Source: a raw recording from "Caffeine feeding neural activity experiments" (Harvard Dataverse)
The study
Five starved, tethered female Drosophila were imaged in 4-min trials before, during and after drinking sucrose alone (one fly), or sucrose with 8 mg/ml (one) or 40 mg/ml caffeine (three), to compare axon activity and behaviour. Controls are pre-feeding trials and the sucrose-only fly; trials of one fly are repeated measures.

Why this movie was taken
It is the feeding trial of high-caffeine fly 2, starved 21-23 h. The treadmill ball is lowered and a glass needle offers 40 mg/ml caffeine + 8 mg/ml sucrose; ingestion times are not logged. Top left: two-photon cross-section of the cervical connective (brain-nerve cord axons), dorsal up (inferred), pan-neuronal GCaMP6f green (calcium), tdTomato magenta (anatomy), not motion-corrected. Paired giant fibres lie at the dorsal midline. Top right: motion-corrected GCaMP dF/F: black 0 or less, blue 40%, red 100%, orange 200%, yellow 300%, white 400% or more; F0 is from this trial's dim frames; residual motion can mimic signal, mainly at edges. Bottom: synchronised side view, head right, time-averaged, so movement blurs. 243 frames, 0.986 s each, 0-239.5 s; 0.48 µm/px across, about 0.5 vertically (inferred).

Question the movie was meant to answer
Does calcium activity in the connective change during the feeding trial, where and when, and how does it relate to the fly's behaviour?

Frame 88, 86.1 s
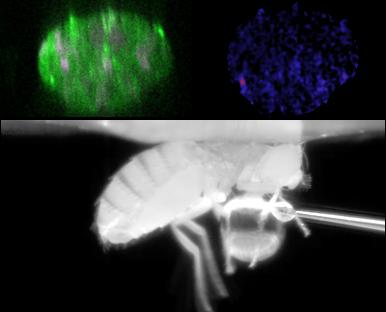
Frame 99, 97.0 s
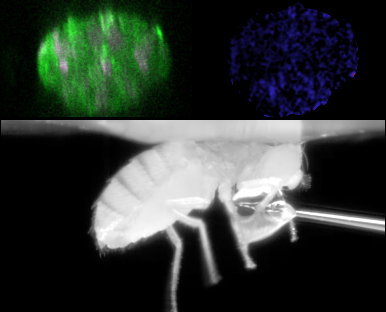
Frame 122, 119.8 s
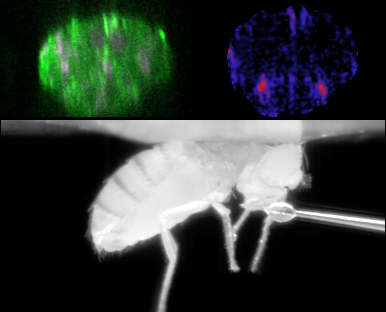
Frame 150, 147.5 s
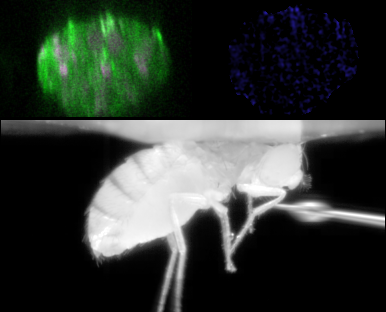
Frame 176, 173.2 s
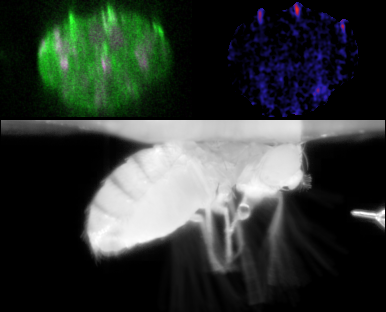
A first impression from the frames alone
The same mirror pair of ventrolateral axon bundles lights twice, each time as a drop runs out. Seen: two nearly mirror-symmetric interior patches peak near 100% dF/F at 119.8 s. They return at the same places, weaker, at 136.6-137.6 s while the legs hold still. Both times the drop is nearly or fully gone and the proboscis reaches the needle tip; the pair is dark while liquid is plentiful. Established: ascending neurons that report proboscis extension exist (PMC10076225). Inference: the pair may report probing of an empty source, the end of a drink, loss of sugar taste or a search command. Interior position, symmetry and repeated location make an edge artefact unlikely, and I know of no described meal-end signal in the connective.

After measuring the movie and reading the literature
Paired neck axons light during feeding, not only its end
In one fly a symmetric pair of nerve bundles in the neck lit up in six bouts: three as a liquid drop ran out, two just after a fresh drop arrived and one with no needle present, so it is not a specific 'drink is over' signal.

First, what could not be tested or came out against the idea. The sucrose-only fly was not offered, no cell identity is available, and drop size was graded by eye. In fly 1, 0 of 2 drop ends with fairly still legs show the pair, though matching axons between flies is approximate. In the main fly, only 3 of 6 bouts are drop ends.

The cervical connective carries all axons between the fly's brain and nerve cord. The first reader saw a mirror pair of ventrolateral bundles light as two drops ran out and proposed a signal for an empty source.

The pair itself is real. Fixed regions reach 69% on both sides at frame 122 against 11% elsewhere, and about 25% at frames 139-140 against 5%. In the raw panel, which I realigned, GCaMP rises 48-49% and 17-19% while tdTomato changes by 4% or less. Motion, the colour display or smoothing therefore did not create it. One-second averaging of 16 scans does hide onset order and dilutes brief events. The dorsal midline brightens too.

The timing claim is incomplete. From frame 71 the pair passes threshold on both sides in six bouts. Three are drop ends, one missed by the reader (100-102). Two, 90-94 and 114-117, follow delivery of a large drop, and frame 91 (29/31%) is at least as strong as the second claimed event. At 172-177 the needle is away while the fly works its proboscis and forelegs. Activity in plentiful liquid was one of the reader's own refuting conditions. All three gradable ends do carry a peak (p=0.012), but windows were chosen afterwards and the frame-122 peak dominates. Frames 1-70 could not be graded.

Proboscis extension alone is a tempting cause, since ascending neurons tracking it are published (PMC10076225). In this fly's unfed trial, 15 bins with air extensions leave the pair within about one percentage point of quiet. A small correlation there (rho 0.49) leaves room for a weak component. Leg movement accompanies five of six bouts but correlates weakly (rho 0.20), and legs are still at 139-140.

My best reading, untested, is a feeding-related engagement or postural state. Against it, one drop arrival, needle contact near 81-83, needle withdrawal and movement at 182-186 bring no pair.

The source paper, in the passages read, reports feeding-period fluorescence and activity waves, not drinking-aligned events. Feeding halts use Foxglove neurons and grooming halts ascending BRK neurons; no link to this bundle can be made. Five searches found no report of it. It is a modest lead from one fly.

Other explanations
1) Meal-end / empty-source / search signal (about 12%). For: 3 of 3 gradable ends in this fly, strongest peak at an end. Against: on at 2 of 3 arrivals and once with no needle; 0 of 2 ends in fly 1.
2) Proboscis extension as such, e.g. PE ascending neurons (about 10%). For: proboscis far out at 121-123, 138-140, 175-177; small within-bout correlation with extension in the unfed trial, rho 0.49, p=0.007, possibly residual motion. Against: same fly unfed, 15 bins with air extension (frames 94-118) give pair minus surround 0.57±1.07 vs quiet -0.36±1.41 (max 2.1 vs 3.8 in quiet); a partial extension held through 227-243 gives -0.14. Caveats: short extensions are diluted by averaging; plane judged alike only by outline overlap.
3) Leg movement / arousal (about 18%). For: leg movement accompanies 5 of 6 bouts; weak positive correlation, rho 0.20, p=0.009. Against: strong-motion frames 81, 82, 125, 131, 183 have no pair; legs still at 139-140.
4) Motion or focus artefact (about 5%). Against: interior, symmetric, tdTomato flat, same pattern in raw GCaMP. For: image shifts of about 2-3 px occur around 123-125, but the pair peaks earlier.

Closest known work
Nearest: PMC10076225 (opened, passages). PE ascending neurons ramp over trains of spontaneous proboscis extensions and target the gnathal ganglia. Same: proboscis-linked axons in the connective. Differs: here the pair stays near quiet level in 15 air-extension bins of the same fly. Left as new: only that an unidentified ventrolateral pair in one fly is active in bouts around drop arrival, depletion and once without a needle.
PMC9411199 (opened, passages): same preparation and data; caffeine-related waves, not local events tied to drinking.
PMC11446846 (opened, passages): sugar-recruited Foxglove (Bluebird weakly) neurons in feeding halts; BRK ascending neurons in grooming halts. Same: feeding or halting state, some of it ascending. Differs: the passages read give no drinking-aligned connective recording; cell identity unknown here.
PMC7920550 (search abstract only, not opened): Piezo gut neurons sense crop stretch to limit meals; a volume signal, not a connective recording.

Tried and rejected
Edge/motion artefact: realigned raw GCaMP and tdTomato, rejected. Generic proboscis extension: unfed trial of the same fly, not supported. Leg movement as sole driver: weak correlation, not supported as sole cause. Proportional ROIs in fly 1 and fly 3: weak and noisy, not decisive. Not run: objective drop area or proboscis length (liquid hides the mouthparts; drop state graded by eye), sucrose-only fly (not offered), identified driver lines, full-rate data. Positive control: frame 122, visible by eye, is recovered at 69/69%. Colour inversion error is small (2.4 of 255 at the 99.9th percentile); dF/F below 0 is clipped, which slightly raises all means.

